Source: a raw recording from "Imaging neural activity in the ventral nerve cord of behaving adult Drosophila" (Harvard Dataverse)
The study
The authors open the dorsal thorax of adult flies to record neurons of the nerve cord, or axons passing through the neck connective, by two-photon microscopy while the tethered fly moves its legs on a spherical treadmill.

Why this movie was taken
It is one whole trial of many, collected to assess the functional properties of DNa01, a pair of descending neurons not characterized before; there is no control group. Left: x-z cross-section of the neck connective in a female expressing GCaMP6s (cyan, calcium) and tdTomato (red, activity-independent); both together look white. Cyan rising relative to red reports calcium; shared shifts or changes suggest tissue motion, which is not corrected. Spots are not individually identified, may include other axons, and the fly's left/right is unrecorded. Horizontal scale 0.208 µm/px; vertical is depth, scale unknown, spots optically elongated. Right: simultaneous infrared side view; yellow is a computed tint marking movement during that frame; black means no video (it covers 0.8-245.4 s). 300 frames, 0.821 s apart, each a smoothed mean of 2 scans with one behaviour snapshot, so steps and walking direction are not resolved. Air puffs at 36.9 and 42.9 s.

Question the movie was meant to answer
Does calcium in these axons change with the fly's behaviour, and do different axons change together or separately?

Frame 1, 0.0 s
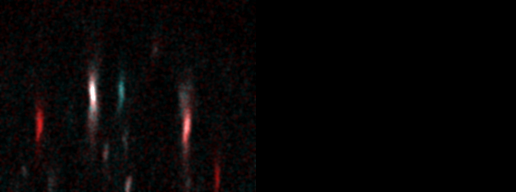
The neck connective carries the fly's descending axons, which take commands from brain to ventral nerve cord, where leg, wing and neck motor circuits lie, alongside ascending axons returning information to the brain. This plane cuts them crosswise, so each elongated spot is probably one axon or a tight group. DNa01 is one pair of descending neurons, one cell per side; the driver evidently labels additional fibres, since more than two profiles appear. When spikes invade an axon, voltage-gated channels admit calcium, GCaMP6s brightens and then fades over a second or more, while tdTomato stays independent of activity. The trial asks whether axonal calcium follows behaviour, including responses to two later air puffs, and whether axons act together or separately.

At the start, the axons differ in their balance of markers. One near the middle is strong in both, its close neighbour shows mostly GCaMP6s, and the outer profiles on both sides are dominated by tdTomato, most purely the outermost ones. The tdTomato-rich axons may be at low calcium, but unequal expression of the two proteins could produce the same differences, so one frame cannot show who is active. No behaviour video exists yet, so whether the fly is walking or resting is unknown.

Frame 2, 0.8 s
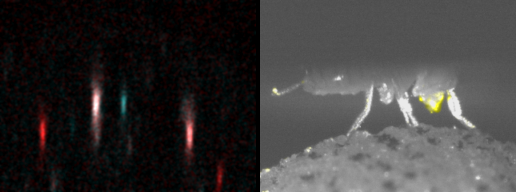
The fly, now visible, is standing rather than walking. Its planted legs and the ball beneath them show little motion, while a short appendage hanging beneath the body between the middle leg and the foremost visible leg is moving, and so, slightly, is the tip of one outstretched appendage at the opposite end. The hanging part is probably the proboscis, though a folded foreleg could look similar at this resolution.

In the connective, the axons move together by about 0.6 µm sideways and also in depth, keeping their spacing, so the tissue itself has shifted. The far axon dims by a similar fraction in both markers, as expected if it moved relative to the imaging plane. The strongest axon loses more GCaMP6s (about 17%) than tdTomato (about 5%), so its calcium may be falling slightly, but one step this small is not clear evidence. Mouthpart or gut movement could tug on the connective, since the oesophagus also runs through the neck, but one coincidence cannot establish that.

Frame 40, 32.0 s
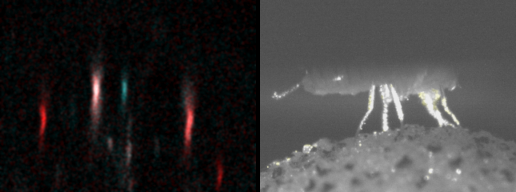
Two axons flanking the GCaMP6s-rich one change calcium separately, and once in opposite directions, as the fly alternates between leg movement and standing, without any puff yet. While the fly still stands, the strongest axon loses about half its GCaMP6s-to-tdTomato ratio by 4.1 s, probably calcium clearing after earlier activity. The first leg and ball movement (4.9-6.6 s) then raises only the farther axon, as does the start of the second bout at 16.4 s. As that bout continues after a brief pause, the two swap: from 19.7 to 21.3 s the far axon falls while the strongest doubles. The third bout, from 26.3 s, raises the strongest further and leaves its counterpart nearly pure tdTomato. By 32.0 s the fly stands and the strongest axon's ratio has fallen somewhat.

Tissue motion cannot easily raise one ratio while lowering the other; it does explain the doubled profiles during bouts, where two scans caught the axons displaced. These two are plausibly the left and right DNa01 axons. In other work the difference in firing between the two DNa01 cells is related to turning (PMC12279373), so they may be trading activity with turn direction, which is unseen here. The outermost axons stay tdTomato-dominated, so activity is not shared across all fibres.

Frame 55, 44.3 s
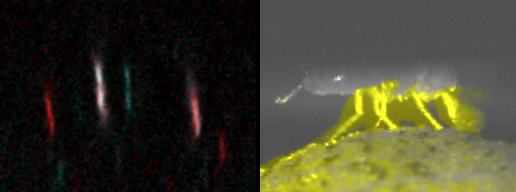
The air puffs set the fly moving, and the two putative DNa01 axons respond in the opposite order after each. While the fly stands, both ratios stay low, the far axon's lowest. By 37.8 s, after the first puff, the legs and ball are moving but calcium has barely risen, perhaps because GCaMP6s responds slowly. By 39.4 s the far axon's GCaMP6s-to-tdTomato ratio has doubled with the strongest still unchanged; the strongest joins by 40.2-41.0 s, and both remain raised as the fly nearly pauses at 42.7 s. With vigorous movement after the second puff, the strongest axon rises further while the far one falls.

The pair can therefore be elevated together, so strict trading does not hold; a shared walking-related drive may be combined with a side-specific, possibly steering, signal. Similar changes occurred in unpuffed bouts, so the puff probably acts by provoking movement, though direct sensory input remains possible. The outermost axons stay tdTomato-dominated and the GCaMP6s-rich neighbour shows no matching change, so the shared displacement and tilt of all profiles cannot explain this selective change.

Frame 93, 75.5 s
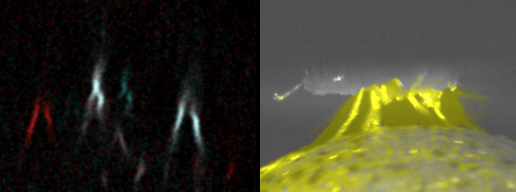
The fly keeps its legs moving long after the second puff, and the two putative DNa01 axons stay active while the lead passes back and forth between them. The strongest axon is clearly the higher at 46-48 s and is still raised as the ball nearly stops at 48.4 s. When vigorous movement resumes by 50.1 s, the far axon gains GCaMP6s relative to tdTomato and the two are level by 51.7 s. The strongest then peaks near 54 s as the far slips, the far peaks near 61 s as the strongest dips, the strongest leads again at 64.0 s, and the far leads once more at 69.8-70.6 s. By 75.5 s both are high.

Calcium lasting some 30 s past the puff fits sustained walking drive better than a direct sensory response. The repeated exchange of the lead, with one ratio rising while the other falls, suggests an added side-specific input, perhaps steering left and right in turn, though turning remains unseen.

The connective is displaced strongly, splitting profiles into pairs between scans, yet both copies of each axon share one ratio and the outermost axons stay tdTomato-dominated. Deeper profiles probably become visible as this motion carries them into the plane.

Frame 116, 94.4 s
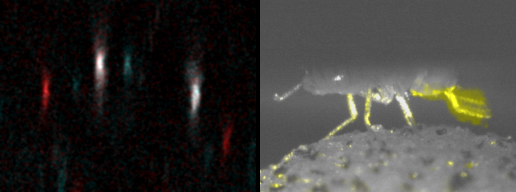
The putative DNa01 pair quietens as the fly stands, but a short bout splits it on the way, and the two axons later recover on different schedules. By 78.8 s the ball has stopped and both GCaMP6s-to-tdTomato ratios are falling. Whole-leg movement at 79.6-81.3 s then raises the strongest axon again while the far one keeps falling, so at 82.1 s, with a foreleg still moving, the strongest remains the higher. With the legs planted at 85.4 s, both are tdTomato-dominated. Vigorous movement is under way at 87.8 s with the far axon starting to rise and the strongest still low. By 91.1 s the far axon is strongly GCaMP6s-rich and the strongest only partly recovered, but it catches up by 92.8 s. This supports a walking-related drive plus a side-specific bias that can change sign, although turning remains unseen.

At 94.4 s the fly has lifted its forelegs off the still ball and is moving them ahead of its body, probably rubbing them together. Both ratios are intermediate. GCaMP6s decays slowly, so this may be left over from the preceding bout rather than grooming-related firing. The profiles are single and straight here.

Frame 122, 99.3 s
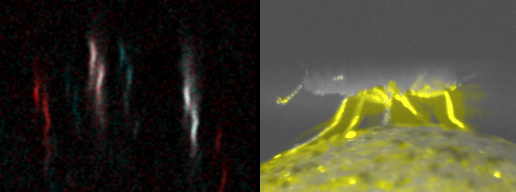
The putative DNa01 pair falls back to low calcium while the fly finishes its foreleg movements and stands, then both axons recover when the whole body moves again, the far one ahead. Both GCaMP6s-to-tdTomato ratios are already falling at 95.2 s, with the forelegs still moving, and reach tdTomato dominance by 96.8 s, with the forelegs held still off the ball. This supports reading the earlier signal as slowly decaying calcium: foreleg rubbing does not sustain this pair's firing as walking-like bouts do.

All the legs and the ball are moving by 97.7 s. The far axon has already gained GCaMP6s and continues to near balance by 99.3 s. The strongest axon starts about a second later and from a lower level; it also rises by roughly half or more, yet stays tdTomato-rich. The drive thus reaches both axons, with an early bias to the far one as in the preceding bout, perhaps a turn on top of walking drive.

The connective also shifts in depth during foreleg movement, so tissue displacement is not peculiar to walking.

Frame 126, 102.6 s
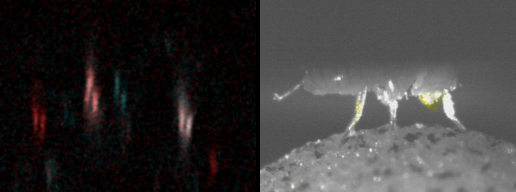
The putative DNa01 pair loses calcium as the fly stops and stands, but the two axons stay unequal. At 100.1 s the legs are still moving as the ball slows, and the far axon remains GCaMP6s-rich. The ball is still by 101.0 s, after which that axon's GCaMP6s-to-tdTomato ratio falls stepwise to slight tdTomato dominance at 102.6 s. This gradual decline probably reflects calcium clearance and slow GCaMP6s unbinding after firing drops, so its lingering signal need not mean continued commands. The strongest axon, only weakly recruited in this bout, rises little if at all before becoming tdTomato-dominated too. Both ratios fall by similar amounts, so stopping lowers the pair without removing most of the difference between them; the side bias outlasts the movement, at least in the calcium left behind.

With the ball still, the short appendage beneath the body, probably the proboscis, moves, and the axons shift in depth and then double between scans. Mouthpart movement could tug the connective, but a large depth shift comes first, at 101.0 s, when that appendage is nearly still. Splitting therefore does not require walking, while its cause remains open.

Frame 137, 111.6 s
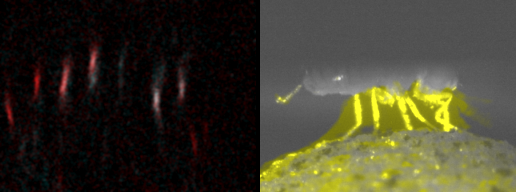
The putative DNa01 pair again splits at movement onset: the far axon is recruited while the strongest stays quiet. As the fly stands to 104.2 s, moving mainly its probable proboscis, the strongest axon becomes more tdTomato-dominated. Legs and ball are moving by 105.9 s, and the far axon's GCaMP6s-to-tdTomato ratio rises, peaking at 106.7 s, with little gain in the other. A third successive bout favouring the far axon suggests a side bias that persists across pauses, perhaps repeated turning one way, though turning is unseen. After the ball stops, the far axon declines only partly by 110.0 s, probably through slow calcium clearance.

At 111.6 s the fly moves vigorously again, but neither axon shows a clear new rise, plausibly because GCaMP6s lags firing. The strongest axon's apparent GCaMP6s gain in one displaced copy is doubtful, because the GCaMP6s-rich neighbour's copy should overlap it. Profiles also split at 108.3 s on a still ball during proboscis-region movement, but stay single at 110.0 s, so such movement does not always separate the scans.

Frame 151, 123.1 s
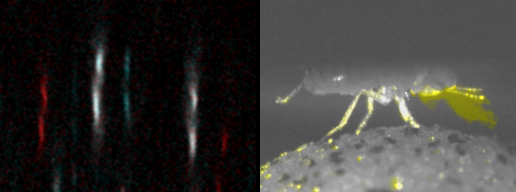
The putative DNa01 pair becomes strongly active during a long, vigorous leg-movement bout, with the far axon again first and the strongest one joining late. By 113.3 s the far axon is GCaMP6s-rich while the strongest is still tdTomato-rich. By 115.7 s both are high, and they remain so through 121.5 s, peaking around 119.0 s. The side bias seen in recent bouts is therefore not fixed: as movement continues, a shared drive, or a changing turn command (turning remains unseen), apparently recruits the second axon.

At 123.1 s the ball is still and the forelegs move ahead of the body, probably rubbing. The far axon has fallen to a balanced ratio while the strongest keeps more GCaMP6s, perhaps because it fired later; both signals are plausibly leftover calcium from the bout. The outermost axons stay tdTomato-dominated and the GCaMP6s-rich neighbour keeps its balance, so the rise is selective. Foreleg movement again accompanies displacement mainly in depth, with each axon's copies stacked rather than side by side.

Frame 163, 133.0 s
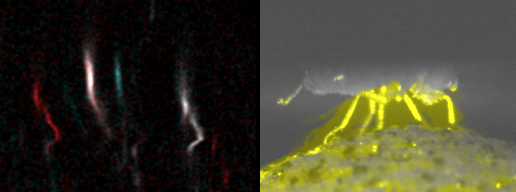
The putative DNa01 pair falls quiet as the fly stands, then repeats its staggered recruitment when movement resumes. With the legs planted on a still ball at 124.8 s, both GCaMP6s-to-tdTomato ratios have fallen, and by 126.4 s both axons are tdTomato-dominated. This supports leftover calcium as the source of their earlier signal during foreleg movement.

Legs and ball move vigorously by 128.0 s, when the far axon is only starting to gain GCaMP6s. It is high at 129.7 s, while the strongest axon remains low and recovers only partly by 131.3-133.0 s. A slower indicator response in the strongest axon is an unlikely cause, because it rose first after the second puff, at 44-46 s; later or weaker drive fits better, perhaps from turning, which is unseen.

The far and outermost tdTomato-rich axons kink at similar depths at 133.0 s. Real bending is not needed to explain this, since sideways motion during a depth scan would make straight axons look bent.

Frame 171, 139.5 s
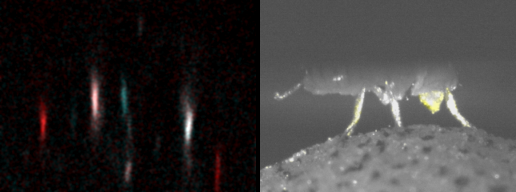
The putative DNa01 pair ends this bout out of step: the strongest axon joins briefly and then drops out, while the far axon stays active through stop-start leg movement. The far axon's GCaMP6s-to-tdTomato ratio rises by 133.8 s as legs and ball move vigorously. The strongest axon reaches near balance only at 135.4 s as ball movement lessens. With the ball still and mainly a foreleg moving at 136.2 s, the strongest axon is already slipping back, and it becomes tdTomato-dominated by 138.7 s.

The far axon remains GCaMP6s-rich through renewed leg movement at 137.1 s and a weaker episode at 138.7 s. Renewed firing probably prolongs this signal, although slow calcium clearance could bridge the short pause. Once the fly stands at 139.5 s, moving mainly its probable proboscis, the far axon falls toward balance. This fits a side-biased drive during leg movement, perhaps steering, though turning is unseen. The outermost axons stay tdTomato-dominated throughout.

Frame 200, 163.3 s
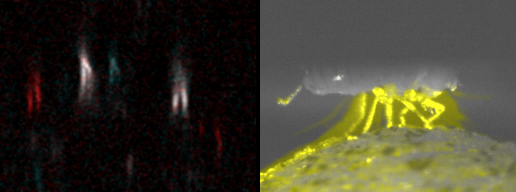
The putative DNa01 pair follows more stop-start cycles, the first joint and weak, the second led by the far axon. With the fly standing at 143.6 s, both are tdTomato-dominated. Leg and ball movement from 146.9 s brings a modest, similar GCaMP6s gain in each. It turns into foreleg movement ahead of the body on a still ball by 149.4 s, and both ratios fall while the forelegs keep moving to 151.0 s, so this probable rubbing does not sustain the pair. Both remain low while the fly stands at 155.1 s, even as the probable proboscis moves.

Vigorous movement resumes by 157.6 s, and by 159.2 s the far axon is strongly GCaMP6s-rich with the strongest only partly raised. The fly then halts at 160.9-161.7 s, and the far axon drops quickly while the strongest holds. Legs and ball move again from 162.5 s, and by 163.3 s the far is near balance and the strongest has climbed to a similar ratio. The convergence thus spans a halt: the far axon's loss is probably clearance after its drive stopped, rather than a shift of drive within continuous walking. The outermost axons stay tdTomato-dominated, so tissue motion is an unlikely cause.

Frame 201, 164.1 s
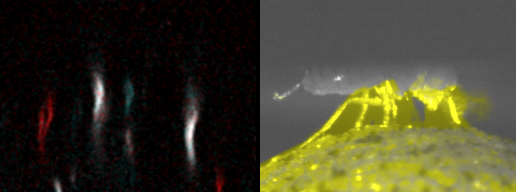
The putative DNa01 pair is now active together as the bout that restarted 1.6 s earlier continues, the strongest axon having caught up with the far one. The strongest axon moves to near balance or slightly above, and the far axon regains a little GCaMP6s relative to tdTomato while legs and ball keep moving vigorously. Both rise by a similar small step, which fits a shared drive after the earlier one-sided recruitment; a changing turn command is also possible, but turning is unseen. The far axon's recovery on renewed movement supports reading its drop by 163.3 s as an effect of the preceding halt rather than a lasting handover.

The axons have moved together by about 2.5 µm sideways and also deeper. Both axons' copies now overlap more, so their extra brightness is not itself evidence of calcium. The unchanged tdTomato-dominated outer axons make the ratio gains more credible, though they are small.

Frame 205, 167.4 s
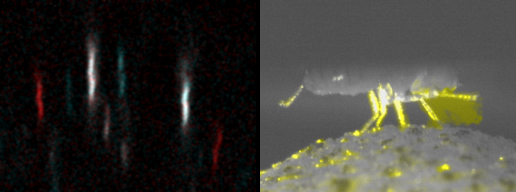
The putative DNa01 pair rises further and then drifts apart: both axons gain calcium, the far one more, before the strongest slips. The far axon's GCaMP6s-to-tdTomato ratio climbs from near balance at 164.1 s to clearly GCaMP6s-rich by 165.8-166.6 s, with the legs still moving but the ball moving less than before. The strongest axon also rises, to slightly GCaMP6s-rich, peaking at 166.6 s. The shared drive therefore continues for a couple of seconds with a modest far-axon bias growing on top of it.

By 167.4 s the ball has nearly stopped and a foreleg sweeps forward, raised off it; both ratios are slipping, yet the far axon remains the higher. Slow calcium clearance after late firing probably explains this, since foreleg movement did not sustain the pair earlier; a late steering command is possible, but turning is unseen. Profiles split and rejoin, while the outermost axons stay tdTomato-dominated, so motion does not explain the far axon's rise.

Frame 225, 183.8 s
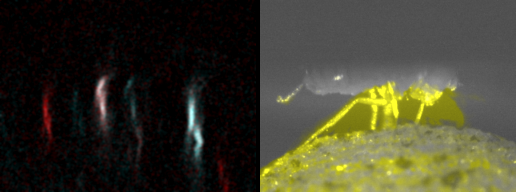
The putative DNa01 pair shares activity in one leg-movement bout, falls quiet as the fly stands, then diverges in the next. With legs and ball moving vigorously at 169.9 s, the far axon has dropped to near balance while the strongest is somewhat lower. The strongest then rises, and by 172.4 s both are equal and balanced. Both are already falling as movement ends; by 175.6 s the fly stands and both are tdTomato-dominated, the strongest more so.

Vigorous movement is back by 178.1 s, but both ratios remain low, probably because GCaMP6s lags firing. That frame also separates the two scans widely in depth and sideways without raising either ratio, so displacement alone does not mimic activation. By 181.4 s the far axon is strongly GCaMP6s-rich while the strongest stays low, rising only partly by 183.8 s as movement continues. Similar-looking bouts thus recruit the pair differently, consistent with a side-specific, perhaps steering, drive; turning is unseen. The outermost axons stay tdTomato-dominated.

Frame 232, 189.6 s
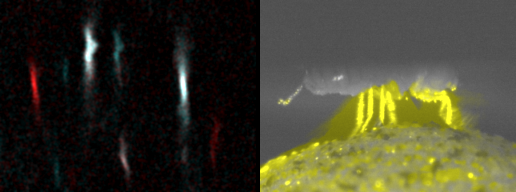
The putative DNa01 pair becomes jointly active again during uninterrupted leg movement, as the strongest axon joins the far one several seconds late. The far axon stays GCaMP6s-rich throughout, easing a little from its peak, while the strongest is still tdTomato-rich at 183.8-185.5 s, nears balance by 187.1 s and is GCaMP6s-rich by 188.8-189.6 s. Roughly five seconds separate its rise from the far axon's, too long for GCaMP6s kinetics alone, so its firing probably increased later.

This order resembles the bout near 113-121 s, though the lag is longer here, suggesting that shared drive builds during sustained movement or that a turn bias relaxes. The legs and ball move vigorously before and after the strongest axon joins, so movement alone does not predict its activity; turning remains unseen.

Both displaced copies of the strongest axon show the gain at 187.9 s. The outermost axons stay tdTomato-dominated, as does a deeper profile that tissue movement probably carried into view, so the recruitment is selective.

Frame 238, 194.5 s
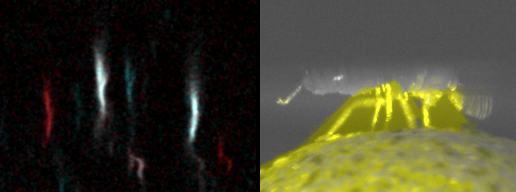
The putative DNa01 pair has settled into sustained joint activity, with the strongest axon holding the level it reached late in the last interval. Both axons stay GCaMP6s-rich or near-white throughout while the legs and ball keep moving vigorously. Neither shows a clear new rise or handover; the far axon's paler ratio at 192.9 s and the strongest axon's duller second copy at 193.7 s are brief and within frame-to-frame variation.

Nearly five seconds without decline suggests continued firing, since these ratios fell within a few seconds whenever the fly stopped. Shared walking drive would explain this, but so would rapidly alternating turns, each driving one axon, because GCaMP6s is too slow to separate commands a second or so apart. Joint signal therefore need not mean simultaneous firing, and turning remains unseen.

The profiles shift, double and kink together, yet the outermost axons stay tdTomato-dominated and the GCaMP6s-rich neighbour keeps its balance, so this plateau remains selective to the pair.

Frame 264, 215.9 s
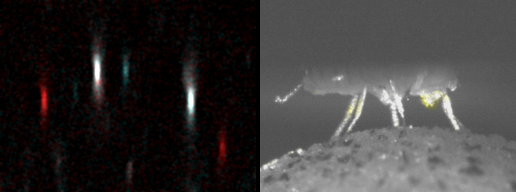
The putative DNa01 pair stays jointly active through most of this long leg-movement bout, then briefly reverses its usual bias before the fly stops. Both axons remain balanced to GCaMP6s-rich through 205.2 s, and the far one is clearly GCaMP6s-rich at 208.5 s. By 212.6 s, with legs and ball still moving, the far axon has slipped to slight tdTomato dominance while the strongest is GCaMP6s-rich. These opposite changes argue against tissue motion and against a permanently weaker drive to the strongest axon; they fit a side-specific command that shifts within walking, perhaps with an unseen turn.

At 215.9 s the fly stands on a still ball, moving mainly its probable proboscis. The strongest axon has fallen to near balance, while the far one has regained GCaMP6s, so it probably fired again before the stop. Both signals are plausibly leftover calcium, as after earlier bouts. The outermost axons stay tdTomato-dominated, and all profiles are now single and straight, as expected when the connective is quiet.

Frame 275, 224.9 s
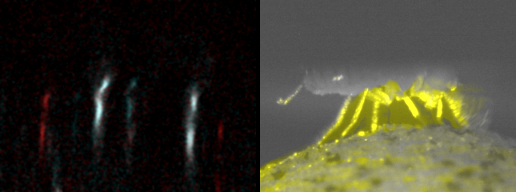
The putative DNa01 pair quietens while the fly stands, then both axons are recruited together when it moves again, the strongest if anything first. With the legs planted and the ball still at 217.5 s, the strongest axon has become tdTomato-dominated and the far one has fallen to near balance, supporting leftover calcium as the source of their signals at 215.9 s. Legs and ball move vigorously from 218.3 s. By 219.1 s the strongest has regained much of its GCaMP6s while the far has barely changed from its higher level. By 220.0 s both axons are GCaMP6s-rich, and they remain raised through 224.9 s, the far one slightly paler at the end.

The strongest axon thus rises within about a second of movement, not several seconds late as in many earlier bouts. Shared drive therefore need not build slowly during movement; this bout may instead start with little side bias or with one toward the strongest axon, or with quickly alternating turns, which are unseen. The outermost axons and a deeper profile stay tdTomato-rich despite strong displacement, so the rise is selective.

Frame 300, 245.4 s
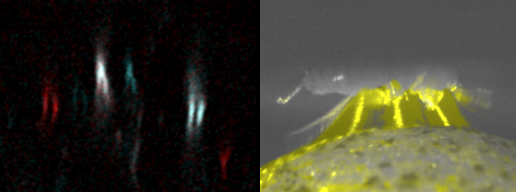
The putative DNa01 pair first dips together as walking falters, then separates: the far axon returns to high calcium while the strongest drops, partly recovers, drops for longer and returns. At 225.7-226.5 s ball movement drops sharply and the forelegs move ahead of the body, and both ratios fall by 227.4 s. With vigorous movement the far axon is GCaMP6s-rich again by 228.2 s, but the strongest reaches balance only by 231.4 s. The fly halts briefly at 232.3-233.1 s and both slip. When it moves again, the far axon recovers within a few seconds while the strongest stays mostly tdTomato-rich through 242.1 s; their contrast is greatest around 237-242 s. By 245.4 s the strongest is near balance.

The halts explain the start of each drop, through calcium clearance, but not why the strongest stays low for some nine seconds of renewed leg movement, so leg movement alone does not set its activity. Joint recruitment can thus precede one-sided activity as well as follow it, favouring a fluctuating side-specific, perhaps steering, drive; turning is unseen. Both displaced copies of each axon generally agree, and the outermost axons stay tdTomato-dominated, so motion does not explain the split. Across the trial, calcium in this pair rises with whole-leg movement, sometimes together and often separately.

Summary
Descending axons carry commands from the brain through the neck connective to leg motor circuits; spikes admit calcium, brightening GCaMP6s relative to tdTomato. Two axons, plausibly the DNa01 pair, had lower ratios while the fly stood (both low at 85.4, 126.4 and 155.1 s) and higher ones during whole-leg movement. Before any puff, early movement raised only the far axon, the two swapped at 19.7-21.3 s, and a later bout raised only the strongest. After the first puff (36.9 s) the far axon rose first; after the second (42.9 s) the strongest rose while the far fell. Activity continued with leg movement to about 77 s, the lead passing between them. In later bouts the far axon often rose first (87.8, 105.9, 129.7, 181.4 s), with the strongest joining late or weakly. Both were high near 119 and 189-210 s, the bias reversed at 212.6 s, and both were high by 220.0 s, the strongest rising first. They dipped together at 227.4 s, then separated. Signals usually faded over seconds after stopping, probably through calcium clearance and slow indicator unbinding. The outermost axons stayed tdTomato-dominated, so recruitment was selective.

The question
The movie answers partly. Calcium in the putative pair does change with behaviour: average ratios were 0.57 (strongest) and 0.66 (far) outside whole-leg movement and 0.88 and 1.06 during it, following leg movement by about 1-2 s, and foreleg rubbing did not sustain them (94.4-96.8, 149.4-151.0 s). The axons change both together (119.0, 194.5, 220.8 s) and separately (20.5, 54-70, 181.4, 212.6, 237-242 s); their ratios correlate at 0.56 overall but only 0.38 during movement. Opposite changes, with tdTomato-dominated outer axons, make tissue motion an unlikely explanation. What the separate activity encodes remains open. Steering fits: in paired DNa01 recordings elsewhere, the firing difference between sides was related to turning, and DNa01 was hyperpolarized when the fly stopped (PMC12279373). Turning was not resolved here. Whether firing precedes or follows movement is also unclear with this slow indicator. This is one fly and one trial, without confirmed axon identities.

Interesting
First, the far axon often rises seconds before its partner (about five seconds near 179-184 s), but the order reverses after the second puff and at 218-220 s. This could reflect fluctuating turn commands or unequal drive to the two sides. I am confident of the lag but not its cause; recording ball rotation with faster paired imaging, in several flies, would test it.

Second, foreleg rubbing and probable proboscis movement do not sustain the pair's calcium, suggesting a command specific to walking-like movement rather than general arousal. My confidence is moderate, because rubbing was brief and always followed activity. Longer grooming bouts starting from rest, with tracked legs, would test this; silencing DNa01 could show whether walking or turning needs it.

Third, the connective shifts and its profiles split even on a still ball (101.0-102.6, 108.3 s). Across 72 still frames, splitting was weakly associated with probable proboscis movement, but displacement from frame to frame was not, so the oesophagus, gut or neck muscles could all contribute. I am confident of the shift and unsure of the cause. Fixing the proboscis, or evoking extension with sugar while tracking tdTomato, would test it.

